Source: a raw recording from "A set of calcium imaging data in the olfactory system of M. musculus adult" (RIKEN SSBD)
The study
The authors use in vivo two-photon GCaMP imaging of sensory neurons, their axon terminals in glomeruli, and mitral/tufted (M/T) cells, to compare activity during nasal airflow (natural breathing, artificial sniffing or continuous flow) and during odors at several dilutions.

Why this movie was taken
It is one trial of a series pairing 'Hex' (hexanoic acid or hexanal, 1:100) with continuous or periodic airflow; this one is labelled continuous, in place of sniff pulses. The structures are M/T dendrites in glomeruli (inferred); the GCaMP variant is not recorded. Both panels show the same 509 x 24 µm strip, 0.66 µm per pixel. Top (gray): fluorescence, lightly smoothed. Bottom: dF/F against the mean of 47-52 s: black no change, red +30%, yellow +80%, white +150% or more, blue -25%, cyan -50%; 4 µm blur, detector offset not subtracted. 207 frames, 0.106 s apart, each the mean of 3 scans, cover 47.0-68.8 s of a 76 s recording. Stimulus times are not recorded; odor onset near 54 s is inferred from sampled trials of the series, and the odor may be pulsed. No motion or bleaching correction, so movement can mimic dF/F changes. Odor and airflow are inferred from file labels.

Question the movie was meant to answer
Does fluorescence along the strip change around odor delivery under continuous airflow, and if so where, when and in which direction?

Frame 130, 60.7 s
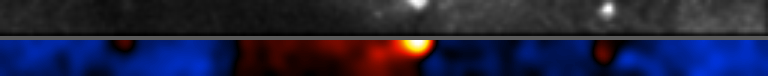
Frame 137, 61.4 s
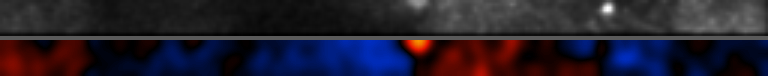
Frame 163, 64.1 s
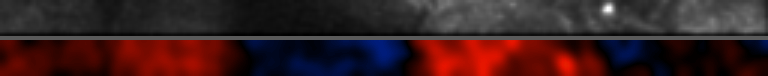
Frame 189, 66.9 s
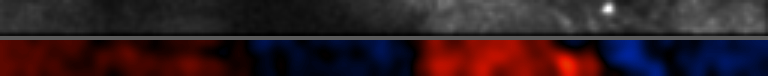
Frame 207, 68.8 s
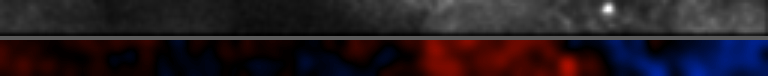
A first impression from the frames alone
Tufts suppressed during odor switch to a rise lasting more than 7 s after it. Frames: this tissue sits about 10–20% below baseline through bursts 2–10, crosses baseline near 61.0 s, reaches about 20% (30% in places) by 62.3–63.8 s, and is still 10–15% up at 68.8 s with no new burst. Notes: the same reversal appears in the other trials of this strip. Knowledge: post-inhibitory rebound in single neurons usually lasts well under a second to about a second, and GCaMP decay adds little. Inference: several seconds suggests a network after-response, such as persistent sensory or external tufted cell drive, lasting disinhibition or slow modulation, possibly a glomerular OFF response. A repeatable focus or blood-volume change is the main rival, because fine processes also look sharper there.

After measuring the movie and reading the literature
Silenced smell-circuit patches brighten for seconds after odor
In one strip of a mouse's olfactory bulb, a patch of nerve-cell dendrites that dimmed during an odor became brighter than before about a second after the last odor burst began, and was still brighter more than seven seconds later, in all four recordings opened.

What cannot be settled comes first. There is no calcium-insensitive colour, z-stack or blank-odor trial, and everything comes from one strip and one odor. That the light is calcium in mitral/tufted tufts is inferred, and the cause of the change is untested.

The change itself is clear. Tissue between the sharp border and the bright body dims during odor by 9, 10, 17 and 16% in four of four movies, then rises above its earlier level by 20, 17, 11 and 12%. It is still 14, 14, 8 and 4% up after 68 s. In the main movie it crosses baseline 1.1 s after the last burst begins and climbs until about 64 s. The level before odor is flat. The gray panel shows the same rise, so blur and baseline division did not make it.

It is not confined to one glomerulus. A far-left region is also suppressed then raised, and a strongly driven region does the opposite, each in four of four. But the far-right region is suppressed without overshoot, and a driven region overshoots after a trough. The response depends on the glomerulus and not simply on what it did during odor.

Movement was the chief concern, and some measurements favour it. After odor the bright body sits 0.1-0.2 um to the left, and a nearby process loses contrast. A motion model using a wide window predicted the full rise in the two periodic trials, though not in the continuous ones. That window includes light from the rising tissue. Limited to the body, the model predicts no rise in four of four, though it explains little variance before odor. Brightness, shift and blur account for 23-31% of the spatial pattern.

What remains matches the pre-odor sniff-driven pattern from other trials, with partial r 0.61-0.70 in four of four. That pattern is not movement: neighbouring structures shift by at most 0.04 um between sniff peak and trough, while the tissue brightens by 35-38%. One comparison region showed a weak match in one trial, and another a negative one. In both periodic trials the floor rises, with a modest 15-27% growth of the rhythm. A calcium after-response is therefore the best reading; a local focus change remains possible.

Duration and selectivity make single-cell rebound less likely. Lifted inhibition, prolonged tufted-cell drive and a flow change at odor end all remain open.

Off responses and suppression in mitral/tufted glomeruli are known, as is rebound in inhibited juxtaglomerular cells. The seconds-long sequence and its airflow pattern were not in the passages read. The source paper was not found and may show these traces. I call it a repeatable new case of a known kind.

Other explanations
1. Focus or lateral movement (about 10%). For: no motion correction; the body's centroid sits 0.5-0.8 enlarged pixel (0.1-0.2 um) left after odor in 4/4; D itself registers 0.35-0.5 pixel off after odor but not during it in the movies listed; fine-detail contrast in D rises 1.34-1.55-fold there; a thin process nearby loses 10-27% of its contrast in 4/4. The wide motion model above is also for it. Against: movement and blur terms explain only 23-31% of the pattern; body area returns near baseline in 4/4 after swelling during odor, when D is dim; opposite signs across sharp borders. The body's peak is saturated, so constancy of its peak is not evidence. A local axial shift is not excluded. 
2. Blood volume or other non-calcium brightness (about 10%). For: slow and repeatable. Against: match to the sniff pattern, mirror sign in C. Not directly tested. 
3. Cell-intrinsic rebound (about 10%). For: D and A were suppressed. Against: G was suppressed too without a rise, B rose after being driven, and the peak is 3-4 s late. 
4. Odor-off or valve/flow change acting on sensory input (about 15%, included in the input after-responses). For: fixed timing, several glomeruli. Against: sniff modulation continues with similar amplitude. Needs a blank trial. 
5. Bleaching, baseline drift, display scale: rejected by flat baseline, opposite signs and agreement of both panels.

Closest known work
Nearest: PMC8474650 (opened, passages read), two-photon M/T glomerular calcium in mouse: on-and-off responses 28/500, off responses 2/500, off increase then suppression 2/500, suppressed 9/500. Same: off increases and suppression in M/T glomeruli. Differs: the passages read do not describe suppression followed by a rise lasting seconds, nor its fine pattern. 
PMC3578271 (opened): juxtaglomerular OFF cells; odor-inhibited cells with rebound spiking in 4/7. Differs: cell bodies, no tuft-wide multi-second rise in passages read. 
PMC4219419 (opened): occasional mitral off-responses, none in almost 1000 external tufted cell-odor pairs; cell bodies. 
PMC8059884 (opened): suppressed M/T calcium nearly always accompanied by suppressed glutamate; compatible with an input-side cause. 
PMC8578712 (opened): under glutamate blockers suppressive tuft responses are replaced by a slow tonic increase; not post-odor. 
PMC6397952 (opened): M/T spikes sensitive to concentration decrements at single-sniff scale. 
PMC5719977, PMC8275716, PMC11908152 (term searches only): nothing relevant found. Patterson et al. 2013 on odor afterimages is a lead from memory, not opened. 
Left as new: the suppressed-then-raised sequence lasting seconds in tufts, its match to the airflow pattern, and the mirror sign in the driven neighbour.

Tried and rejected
Lateral shift alone (R2 0.03-0.07), mean brightness (0.14-0.24), sharpening (0.18-0.25); all with blur and second derivatives 0.23-0.31. Wide-window body motion model: predicts the rise in 2 of 4 trials, but contaminated by D's own light; tight-window model predicts none in 4/4. However, the tight model also explains little pre-odor variance (R2 0.01-0.10), so it shows only that body movement does not track D. Universal 'suppressed goes up, driven goes down' fails for G and B. Source paper not found. Processing: the 4 um blur and baseline division affect only the colour panel, and the rise is also in the gray panel; averaging three scans cannot produce a rise lasting seconds. The excerpt ends at 68.8 s, so the true duration is unknown, and the first 47 s are unseen, so the pre-odor level may itself not be the resting level.

